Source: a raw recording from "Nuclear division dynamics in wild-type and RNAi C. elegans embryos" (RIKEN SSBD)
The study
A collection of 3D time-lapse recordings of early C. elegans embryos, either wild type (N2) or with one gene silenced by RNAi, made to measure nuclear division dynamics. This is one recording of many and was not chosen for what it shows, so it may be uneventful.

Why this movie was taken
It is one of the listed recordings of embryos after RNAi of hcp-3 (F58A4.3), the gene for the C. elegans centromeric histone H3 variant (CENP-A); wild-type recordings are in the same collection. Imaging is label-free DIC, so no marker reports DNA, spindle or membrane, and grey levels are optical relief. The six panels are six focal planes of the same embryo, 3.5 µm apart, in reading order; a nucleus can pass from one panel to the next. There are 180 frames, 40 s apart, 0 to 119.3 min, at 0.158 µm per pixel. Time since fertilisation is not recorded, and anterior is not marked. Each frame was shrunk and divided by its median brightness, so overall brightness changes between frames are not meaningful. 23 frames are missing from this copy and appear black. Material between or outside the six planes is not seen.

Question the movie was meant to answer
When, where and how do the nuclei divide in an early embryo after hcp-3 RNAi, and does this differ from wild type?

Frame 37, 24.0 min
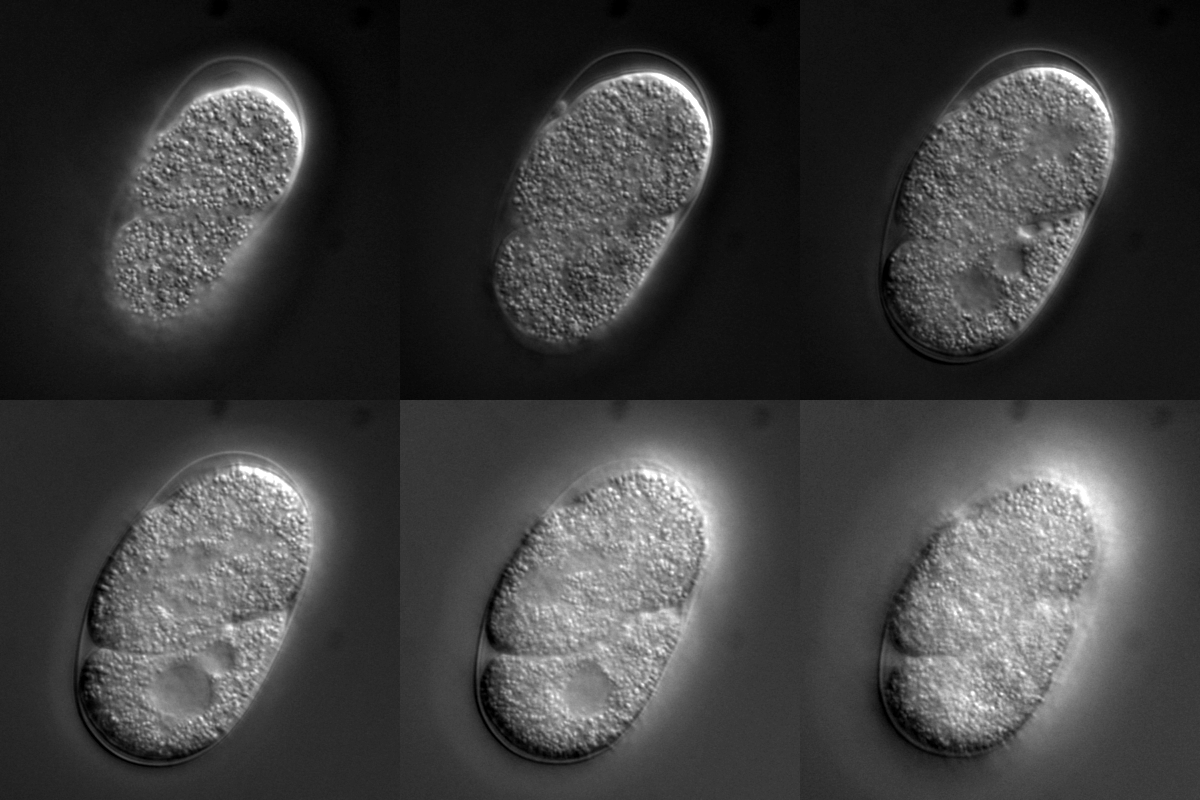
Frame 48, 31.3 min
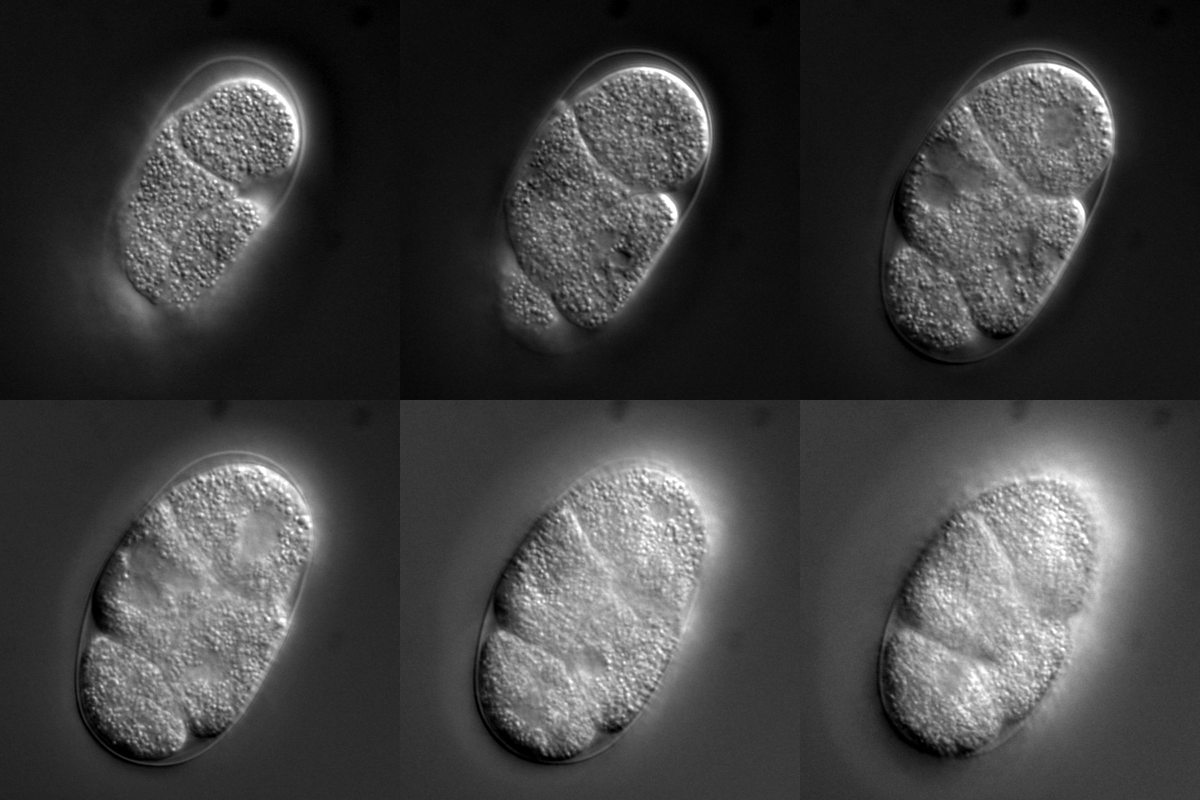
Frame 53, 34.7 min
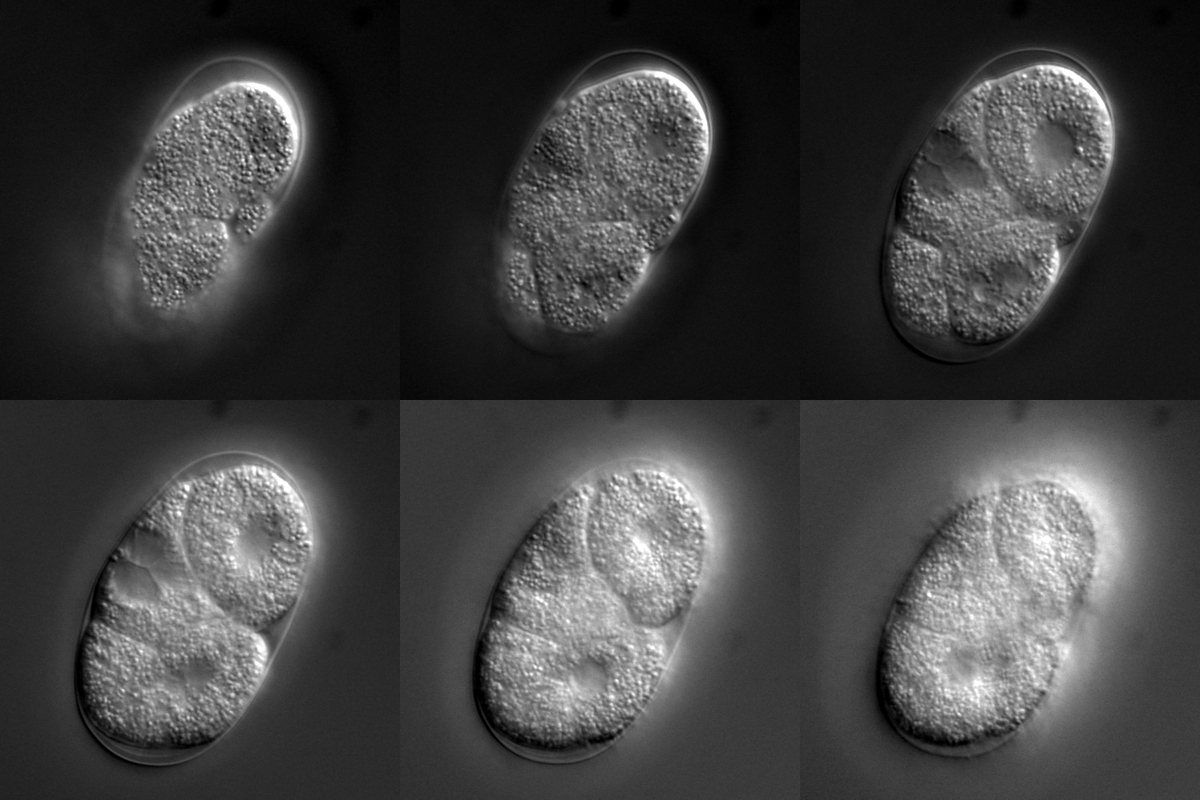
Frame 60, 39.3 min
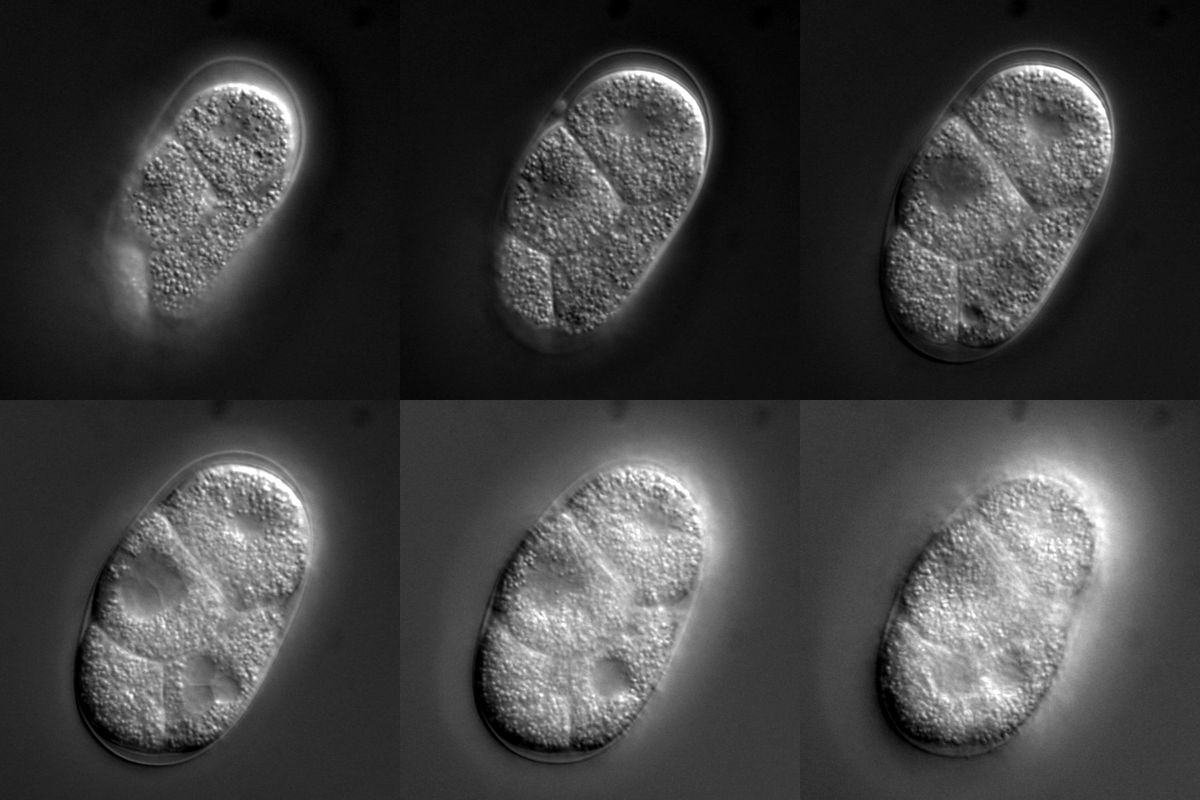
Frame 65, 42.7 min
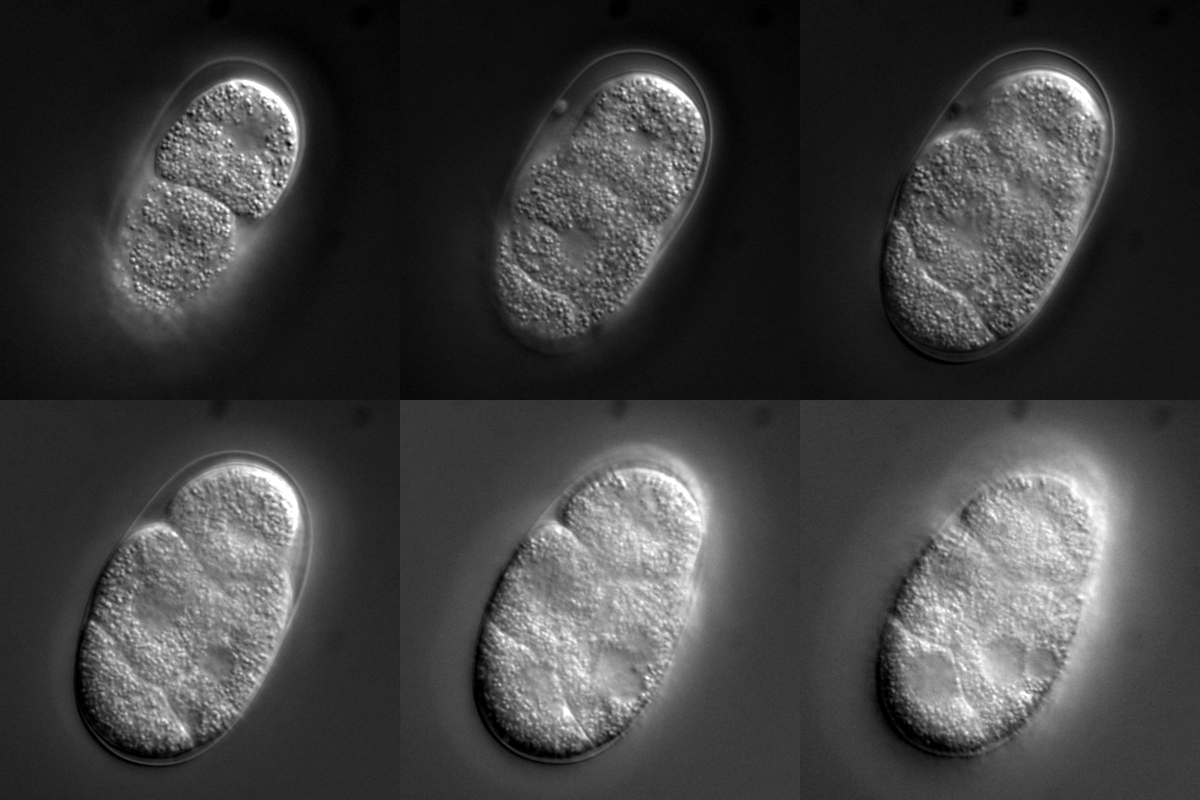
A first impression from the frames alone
Timing loss is concentrated in the P1 lineage early on and is not a simple uniform slowing. Seen: P1 breaks down its nucleus 5-6 min after AB, and EMS about 8 min after ABa, against 1-3 and about 4 min in the wild-type recordings cited in the notes. The AB to ABa interval stretches only from 13-14 to 16-17 min. A cooler stage should scale all intervals similarly. P2 then follows EMS by about 4 min. Inference: damaged or uneven chromatin may lengthen interphase through a checkpoint to which P1 is more sensitive. The P1 lag is missing in a second hcp-3 embryo, so it could reflect how much chromatin P1 happened to receive.

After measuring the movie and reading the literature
P1 lags in one CENP-A-depleted embryo
In one of two worm embryos treated to silence the centromere gene hcp-3, the posterior cell P1 entered division unusually late, but about half of the time it lost was also lost in proportion by its sister cell, and the cause was not tested.

In one of two hcp-3 embryos, and in none of four wild types, P1 enters mitosis unusually late. What causes this could not be tested: no checkpoint was removed and no marker shows DNA.

In wild type AB enters mitosis shortly before its sister P1; nuclear breakdown differs by 1.3-1.8 min. Here it differs by 4.7 min, and the furrows by 4.3 min against 2.0-2.7. The second hcp-3 embryo gives 1.8 and 3.0 min.

The claim that lost time is concentrated in the P1 lineage holds only in part. AB's cycle is itself 22% longer than wild type and AB to ABa 25% longer; P1's is 40% longer. P1's excess over proportional slowing is 2.8 min by nuclear breakdown (1.1-4.4), but by furrowing it cannot be separated from zero. EMS trails ABa by 7 min instead of about 3. Two measures disagree on whether EMS adds delay: its nuclear cycle stretches as ABa's does (ratio 1.14; wild type 1.06-1.16), but its interphase from birth is longer relative to ABa (1.19; 1.00-1.12), though not relative to ABp. P2 follows EMS by 5.7 min, not 4.

P1's delay precedes nuclear breakdown; breakdown to furrow is normal in P1, which argues against a spindle-checkpoint hold. In AB that phase looks slightly long.

P1 holds a main nucleus and small vesicles, while AB's early lobes merge. Later ABp, with a three-part nucleus, enters mitosis about 1.7 min after round-nucleated ABa. That suggests fragmented nuclei are slower. But P2, seemingly single-nucleated, is as delayed as partitioned EMS or more, so the pattern holds in two of three sister pairs. Fragments were not counted.

A stronger interphase response in P1 is known: after replication stress P1 is delayed more than AB and the P lineage most (PMC5058509), and in div-1 embryos P1's delay is checkpoint dependent (PMC2660272). Indices here (AB 1.23, P1 1.45, ABa 1.20, ABp 1.30, EMS 1.33, P2 1.39) broadly follow that order. An interphase delay after chromosome missegregation is the likeliest account, but inferred. What remains new is the hcp-3 case and the unreplicated ABa/ABp split.

Image handling: no projection or averaging was used for scoring, and brightness scaling cannot shift event times. Planes 3.5 µm apart can hide a small nucleus or vesicle, and black frames can move an event by about a frame. That cannot create a seven-frame P1 lag, but it could account for much of the 2.5-frame ABa/ABp split. Scores were by eye and not blind. No source paper was available, and searches read only titles and abstracts.

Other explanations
1. Uniform slowing (cool stage or sick embryo): accounts for about half of P1's lost cycle time. Against it as sole cause: P1/AB interphase ratio 1.33 outside 1.12-1.15 (0 of 4 wild types reach it). For it: normalised furrow excess not significant; temperature unrecorded. Sole cause 0.15.
2. Nuclear fragmentation sets delay regardless of lineage: for, in 2 of 2 sister pairs compared (AB/P1, ABa/ABp) the more fragmented cell is later. Against: P2 looked single-nucleated yet has index 1.39, above partitioned EMS (1.33), so the third pair (EMS/P2) runs the other way; EMS, though partitioned, is not slow relative to ABa by cycle. Fragments were not counted. Main determinant 0.2.
3. Stronger germline spindle checkpoint (preprint abstract in a check, not opened): predicts long NEBD-to-furrow in P1; it is 3.2 frames, within wild type. 0.03.
4. NEBD scoring bias from P1 fragments: the independent furrow still lags 4.3 min against 2.0-2.7, but its normalised excess is not significant. 0.15.
5. Changed cell size or polarity: volumes not measured. 0.05.
Probabilities overlap.

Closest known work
Nearest opened: PMC5058509. It times interphase by DIC in AB, P1, ABa, ABp, EMS and P2 after UV-C (and earlier cells after HU). Same: cortical ingression to NEBD, P1 delayed more than AB, P lineage highest at each round. Different: replication stress, not hcp-3 loss; ABa and ABp highly synchronous, here ~1.7 min apart. Left as new: only the hcp-3 case in one embryo and the unreplicated ABa/ABp split.
PMC2660272 (opened in part): clk-2 and div-1; P1 particularly delayed, ATL-1/CHK-1 dependent. Different cause.
PMC11423810 (opened in part): csr-1 RNAi lengthens mitosis in AB and P1; not interphase.
PMC8714079 (opened in part): knl-2 phospho-mutants; no P1-lag passage returned.
PMC4501849 (abstract opening only): screen on sister division asynchrony; whether hcp-3 is listed was not checked.
PMC13104992 (abstract only): germline-stronger spindle checkpoint.
Brauchle et al. 2003 and Encalada et al. 2000: known only as cited in these papers.

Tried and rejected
Automatic smooth-area traces: spindles are also smooth and fixed windows lost moving P1. Longer P1 mitosis: not seen (3.2 frames). Reader's P2 lag of ~4 min: not reproduced (5.7). My first view that EMS adds no selective delay: narrowed, since cycle and interphase measures disagree. Fragmentation as a general rule: weakened by EMS/P2. Not run: blind rescoring, fragment counts, nuclear volume, checkpoint removal. Searches for an hcp-3 RNAi P1 lag returned none in titles or abstracts.

